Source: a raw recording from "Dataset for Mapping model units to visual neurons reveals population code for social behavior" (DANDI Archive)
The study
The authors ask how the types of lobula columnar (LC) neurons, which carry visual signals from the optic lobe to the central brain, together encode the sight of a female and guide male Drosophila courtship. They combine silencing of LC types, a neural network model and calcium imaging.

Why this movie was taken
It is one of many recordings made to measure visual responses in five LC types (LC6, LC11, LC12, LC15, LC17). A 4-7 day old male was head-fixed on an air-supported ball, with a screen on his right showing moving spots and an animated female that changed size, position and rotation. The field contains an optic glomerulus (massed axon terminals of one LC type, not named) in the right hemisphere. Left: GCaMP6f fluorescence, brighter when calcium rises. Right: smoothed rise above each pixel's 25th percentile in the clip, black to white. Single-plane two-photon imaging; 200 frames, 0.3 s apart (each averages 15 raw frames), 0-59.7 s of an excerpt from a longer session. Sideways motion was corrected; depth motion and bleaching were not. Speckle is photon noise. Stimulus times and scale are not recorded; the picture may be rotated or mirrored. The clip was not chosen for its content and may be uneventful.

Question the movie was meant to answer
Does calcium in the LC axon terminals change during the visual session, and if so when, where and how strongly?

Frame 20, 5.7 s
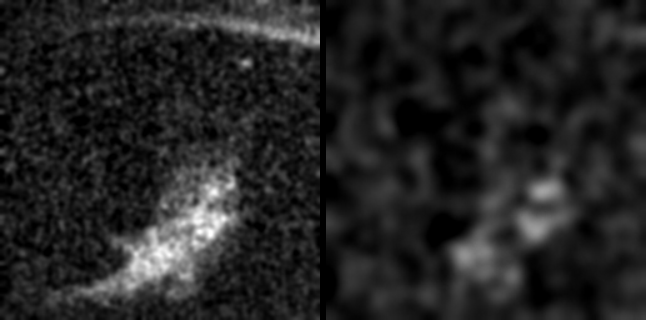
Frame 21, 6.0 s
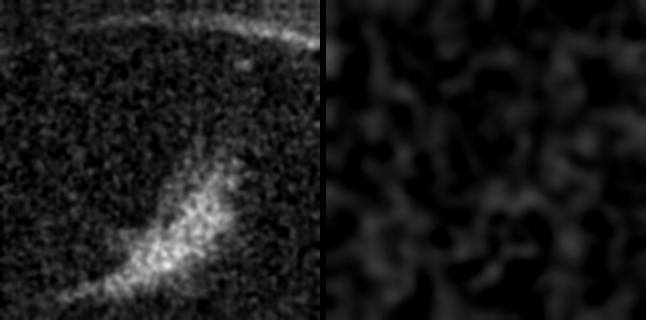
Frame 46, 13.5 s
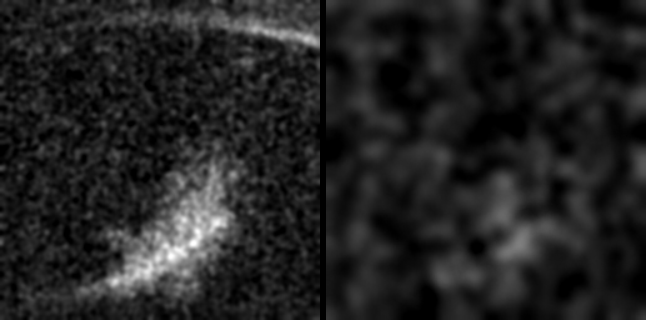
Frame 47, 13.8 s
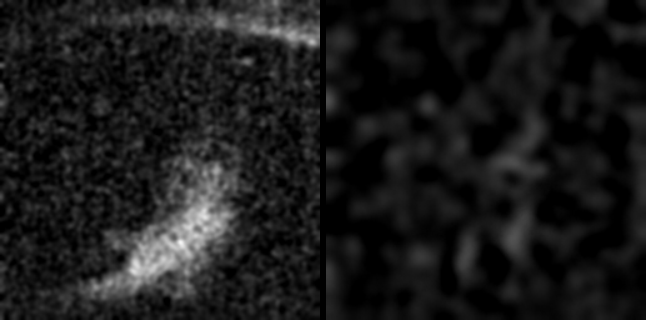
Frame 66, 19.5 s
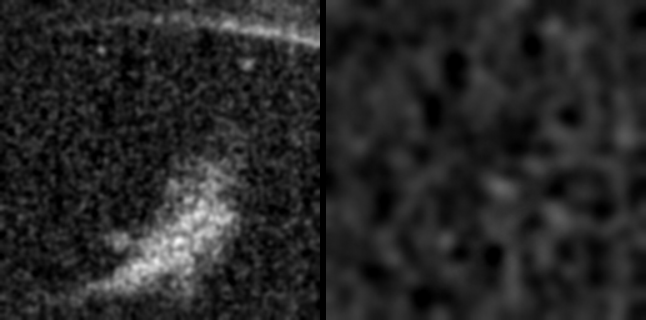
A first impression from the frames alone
Weak volleys and the large burst seem to share a four-part activity motif. Seen: at 5.7 s the raised patches lie close to four places that are active at 49.5-49.8 s (narrowing-end focus, outer-flank focus, edge spur, outer-flank extension). Several of the same places are raised at 26.7-27.0, 41.7 and 45.9 s. The notes report two recurring foci, but the spur and extension appear to recur as well. The spur lies at the dim edge, so high resting brightness alone does not easily explain it. Inference: weak and strong events may recruit fixed groups of axons or terminal clusters, scaled in strength, rather than random subsets of an intermingled arbor. A fixed pattern of indicator density or of sensitivity to depth shifts could also produce a repeating map.

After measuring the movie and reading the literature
Two faint flickers partly repeat a burst's pattern
In one fly, two of seven faint brightenings of a bundle of visual nerve endings lit the same two spots as a later strong burst, at least two others clearly did not, and a strong brightening when stray light fell had a different pattern, so no single four-part pattern covers all events.

The tests this claim needs most, stimulus times, a red marker and the full session, cannot be run here. What can be tested supports a narrower claim: 2 of 7 weak events repeat two of the burst's four parts, and none repeats all four.

The glomerulus is a mass of terminals from many neurons of one LC type. The first reader proposed that faint brightenings use the same four-part group of terminals as the burst at 49.5-50.1 s. The burst does have the four parts (z 10.7-20). After whole-field offset is removed, the events at 5.4-5.7 and 45.6-45.9 s clearly raise the narrowing-end focus (z 6.9, 7.1) and outer flank (z 4.2, 3.3). The spur is missing from both, where a scaled burst predicts 17 and 16 units against -6 and 5 seen (sd 4.3). One frame at 3.9 s does raise the spur by about 2.7 sd, without the rest.

Beyond resting brightness the two events match the burst (r 0.43, p 0.007 each) and each other (r 0.35, p 0.0003), mainly through the two foci. My first simulation said no weak event could be a scaled copy; it was circular. Using independent burst frames, these two are compatible with a weaker copy in the core, two events (13.5 and 21.6-21.9 s) are excluded, 26.7-27.3 s mostly is, and two are undecided. So scaling may hold for two events, not as a rule.

A second strong event, hidden by an offset drop at 0.9-2.4 s, favours different terminals: its own peak exceeds the narrowing end by 62-83 units in held-out frames, while in the burst it is 16-89 lower. The maps still overlap in part over the whole mask (r 0.12-0.38). I infer a dark screen, perhaps a loom.

Processing could contribute. Rigid alignment leaves depth movement: the membrane rises about 19% in the burst and somewhat in frames 19-20 and 153. A membrane-derived map does not resemble the burst, but without a red marker depth is not excluded. Averaging 15 raw frames and smoothing blur boutons; a 60 s excerpt cannot show how often patterns recur.

In five other movies one smaller event clearly resembles its movie's largest; 9 of 12 are not scaled copies, an upper estimate.

An ordinary account suffices: events recruit overlapping sets of branched, intermingled terminals. Wu et al. saw scattered responding axons in a glomerulus cross-section; Morimoto et al. treated putative boutons as units with small receptive fields. The source paper sums over the glomerulus. Comparing repeated and non-repeated stimuli in the full session would decide it.

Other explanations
1. One motif shared by all events, scaled in strength: about 5%. Against: 73-74 and 46 excluded, 90-92 mostly, spur missing where expected in 19-20 and 153-154, different strong map. For: 19-20 and 153-154 fit in the core; 140-142 and 14 not excluded. So the reader's 'scaled' idea survives for two events and two foci.
2. Resting brightness (uneven indicator): explains much raw resemblance (burst v resting r 0.67), but not the two matching events after squared brightness, Laplacian and broad blur are removed. About 10% for those two.
3. Movement in depth: membrane rises about 17 units (19%) in the burst, so some movement or scatter is likely. Frame 153 also has a raised membrane (+8.0, sd 4.0) and frames 19-20 +5.9, +6.5, which counts against my reading. But the membrane-predicted map has partial r 0.09-0.13 with the burst, and membrane level in quiet frames does not predict burst likeness (r 0.04-0.07). No red marker, so not excluded: about 12%.
4. Photon noise: about 3% for 19-20 and 153-154; could account for much of the maps of 14, 46, 90-92, 140-142.

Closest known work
Nearest opened: PMC5293491 (Wu 2016; keyword passages). Localized stimuli evoke responses through a glomerulus cross-section without clear retinotopic arrangement of responding axons (Fig. 12B,C); looms excite several axons spanning the LC6 and LC16 glomeruli; most LC terminals branch through the glomerulus. Same: focal, scattered responses. Differs: known stimuli; no weak-versus-strong map comparison in the passages read. That comparison, in one fly, is all that is left as new.
PMC7744102 (Morimoto 2020; keyword passages): putative LC6 boutons as separate ROIs, receptive fields no wider than about 20 degrees, intermingled axons. Same: fixed boutons answer particular stimuli. Differs: known type and stimuli.
PMC9651947 (2022; keyword passages): shared gain across glomeruli, partly tied to walking; not inside one glomerulus.
PMC8270923 (Xenopus 2021; keyword passages): presynaptic calcium inside an olfactory glomerulus is homogeneous unless stimulus trains are used; other animal and sense.
PMC9849133 (2023): abstract only, not opened.

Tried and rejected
- My first scaled-copy simulation: circular, replaced by independent burst frames. The pooled comparison (r 0.35 v expected 0.82-0.91) used it too and is withdrawn.
- My claim that the spur never recurs: narrowed, because frame 14 is raised by about 2.7 sd.
- Uncorrected right-panel maps: offset. Raw correlations: resting brightness.
- Smoothing 2, 4, 6 px and extra brightness/focus terms: the same two events stand out.
- Membrane depth map and shift fits: do not explain the match.
- Positive control: injected weak bursts are recovered at r about 0.2-0.5, so single-frame events have low power.
- Not possible here: stimulus log, full session, red marker, volume imaging.

